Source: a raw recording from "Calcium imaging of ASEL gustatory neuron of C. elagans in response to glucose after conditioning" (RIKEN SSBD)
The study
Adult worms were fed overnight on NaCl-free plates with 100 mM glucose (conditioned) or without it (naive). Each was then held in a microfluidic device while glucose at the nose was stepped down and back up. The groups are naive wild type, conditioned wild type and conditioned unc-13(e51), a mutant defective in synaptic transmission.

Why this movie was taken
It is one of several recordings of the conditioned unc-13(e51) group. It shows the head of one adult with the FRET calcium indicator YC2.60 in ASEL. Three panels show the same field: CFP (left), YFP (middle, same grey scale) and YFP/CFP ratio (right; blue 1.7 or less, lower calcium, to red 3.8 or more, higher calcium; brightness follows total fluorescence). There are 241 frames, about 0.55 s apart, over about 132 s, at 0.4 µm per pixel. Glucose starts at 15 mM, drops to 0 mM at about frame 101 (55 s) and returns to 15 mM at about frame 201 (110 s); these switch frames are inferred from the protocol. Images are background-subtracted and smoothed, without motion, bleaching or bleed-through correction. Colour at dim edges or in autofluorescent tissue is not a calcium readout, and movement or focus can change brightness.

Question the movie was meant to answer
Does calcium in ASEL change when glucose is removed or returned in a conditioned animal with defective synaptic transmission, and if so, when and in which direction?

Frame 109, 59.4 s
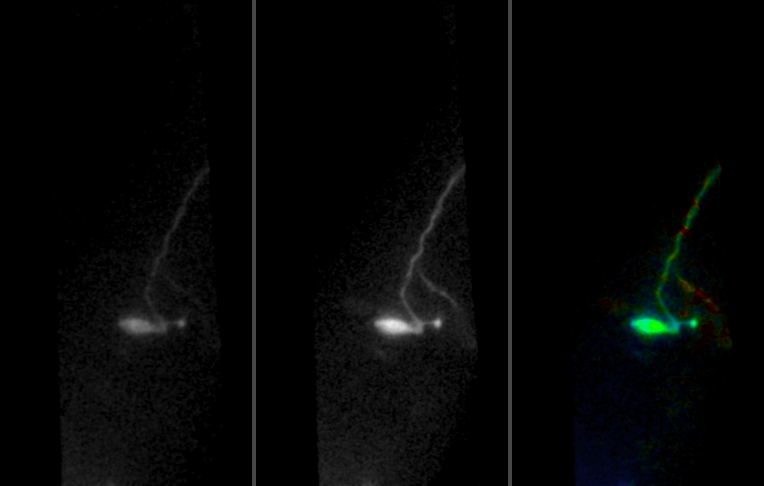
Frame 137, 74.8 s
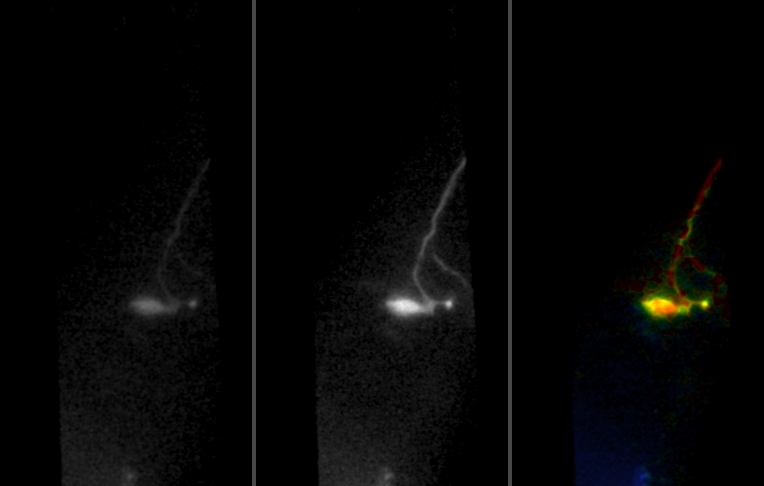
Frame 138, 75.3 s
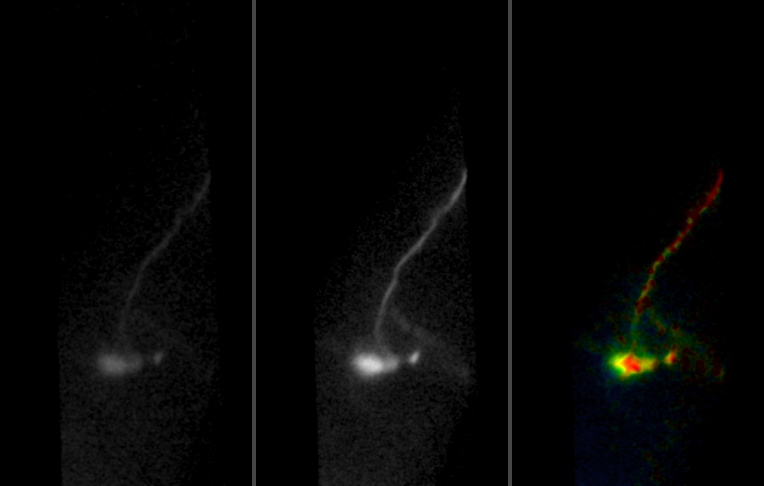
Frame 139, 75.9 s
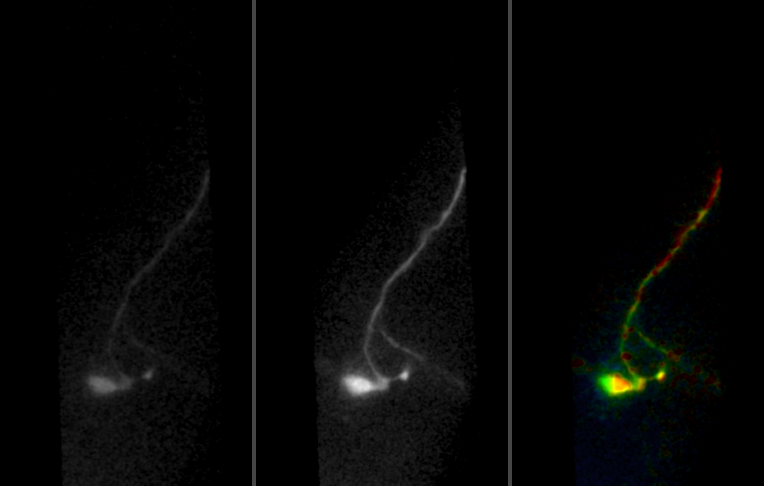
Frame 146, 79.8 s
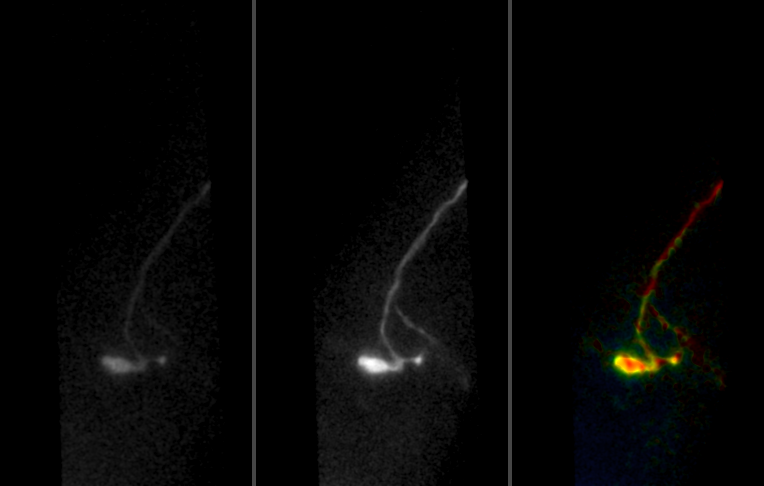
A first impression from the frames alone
Response to glucose removal is interrupted: a moderate rise, near-complete collapse, a second equal rise, then a much larger surge. Frames: ratio is low at 52.8-56.1 s, near mid-scale at 59.4-63.8 s, back in the lower part of the scale at 67.6 s with glucose still nominally absent, at mid-scale again at 71.5 s, and in the upper part at 74.8 s. Soma, swelling and dendrite collapse and recover together. A simple OFF response would rise once and adapt; this one fails, restarts and escalates. Inference: removal may raise excitability slowly, so that each regenerative event is larger than the last, rather than gating a current directly. Slow fluid exchange, residual glucose at the nose or an internal metabolic change could also produce staging. The notes report the sequence but do not ask why the first response switches off.

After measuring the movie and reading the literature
Taste neuron's sugar-removal response stutters in one worm
In one worm, the taste neuron's calcium rose late and only half-way when sugar was removed, fell almost back to rest, then rose to full height; two of five other worms also show deep dips, some worms show large swings even with sugar present, and no other worm builds up step by step.

What cannot be tested comes first. No tracer reports glucose at the nose, and no channel blocker or voltage record exists, so the cause of the stutter is open. One test also went against my earlier claim: the swings are not confined to the sugar-free period.

ASEL normally becomes active when glucose falls. In this conditioned unc-13 animal the ratio stayed near 2.1 until about frame 106, rose to 2.88 at 114, sank to 2.22 at 125-126, returned to about 2.9 at 129, dipped to 2.6, and reached 3.6 at 137-138. The first reader's sequence is real. CFP and YFP moved oppositely in the fall and both main rises, the dendrite followed, tissue did not, and the head moved only 3 px during the fall.

The story of a response that fails, restarts and escalates does not hold. Later peaks level off and decline (3.70, 3.75, 3.31). None of five other animals had a staged onset; all reached 90% of range by frames 103-107.

Deep falls, to below 30% of the response, occur in 3 of 6 movies while glucose is nominally absent: this one, unc-13_12 and conditioned wild type_11. They come at different times, involve soma and adjacent neurite, and mostly show reciprocal channels (14 of 15 steps). The other three hold a plateau or sag slowly.

Large swings also happen with glucose constant. Conditioned wild type_11 has three large falls before the step and three after it, and the naive animal produced one spontaneous transient bigger than its later response. Fluctuation clearly grew without glucose in only two of six movies. Head position also shares about half of the variance here (R2 0.53), although most of the swing remains after removing it.

The simplest reading, inferred rather than shown, is irregular whole-cell activity riding on the glucose response. ASEL can produce all-or-none, EGL-19-dependent depolarisation (PMC6401061), and AWA pulses without UNC-13 (PMC6054637). Faulty fluid exchange remains a serious rival, especially for this animal's late, half-size start.

The source paper (PMC10503759) gives average traces and two numbers per animal, and reports a normal unc-13 response. Passages read do not describe interruptions; figures and raw tables were not seen. What is left as new is small: single animals can be deeply interrupted, and averages hide it. Whether conditioning or unc-13 matters cannot be told from one naive and two conditioned-type groups of this size (four unc-13, one wild type). Dye-timed single traces of all 39 animals would decide.

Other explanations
1) Slow, partial or intermittent exchange at the nose: about 30% for the interruptions, about 45% for the late and half-size onset. For: no tracer; only this animal is late (25% of range at frame 108 against 101-103). Against: several reversals would be needed with a steady head; two animals with prompt onset also dip; WT_10 and WT_11 swing before the step. Not excluded; the decisive dye test cannot be run on these files.
2) First reader's slow build-up of excitability, each event larger: about 5%. Against: equal first humps, later plateau and decline, 0 of 5 other movies with a staged onset.
3) Motion, focus or display: about 5%. Against: reciprocal channels, neurite, flat tissue, no motion at the main fall. For: position R2 0.53 in frames 109-195 and r = -0.65 with position in 104-134.
4) Classical synaptic input: unlikely in unc-13; peptides and gap junctions untested.
5) Osmotic step: unlikely, buffers adjusted to 350 mOsm with glycerol.

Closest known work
Nearest: PMC10503759 (opened): the same experiment as averages; what is left as new is only that single animals can be deeply interrupted. PMC6401061 (opened): ASEL all-or-none, EGL-19-dependent depolarisation to NaCl up-steps; same neuron, different stimulus and method, no repeated collapse in the passages read. PMC6054637 (opened): AWA pulses stochastically in rising diacetyl, varies between animals, persists in neurotransmitter- and neuropeptide-release mutants; different neuron, and a step gives a single pulse. PMC8429449 (opened): ASE NaCl adaptation with unc-13(e51); not repeated dips. Others seen only as search openings.

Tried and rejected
Could processing have made it? The background subtraction, smoothing and de-gamma are shared by all pixels; tissue ratio does not follow the soma (r = -0.29), and a check used unsmoothed-ratio grey panels, so unlikely. Stills did mislead: excerpting hid the 132-133 dip and everything after 137 was left out of the window. Averaging over animals would remove, not create, the dips.
Duplicates: none in 95-144. Common valve event: dips differ in time between movies. Regular rhythm: weak autocorrelation (0.13 at lag 24; 0.41 at lag 41 in unc-13_12, too few cycles). Specificity to glucose absence: tested and not supported. The count of falls above 30% is crude: it also scores 1 in unc-13_10, unc-13_7 and naive WT_10, which have sagging plateaus. Conditioned WT_11's dip at 122 overlaps head motion (up to 14 px per frame); its dips at 173 and 188 do not (at most 5 px). CFP and YFP detrended correlation is positive (0.45) in naive WT_10, so its small plateau ripples are not clean calcium. Lead of dendrite over soma: not tested, 0.55 s frames too coarse.

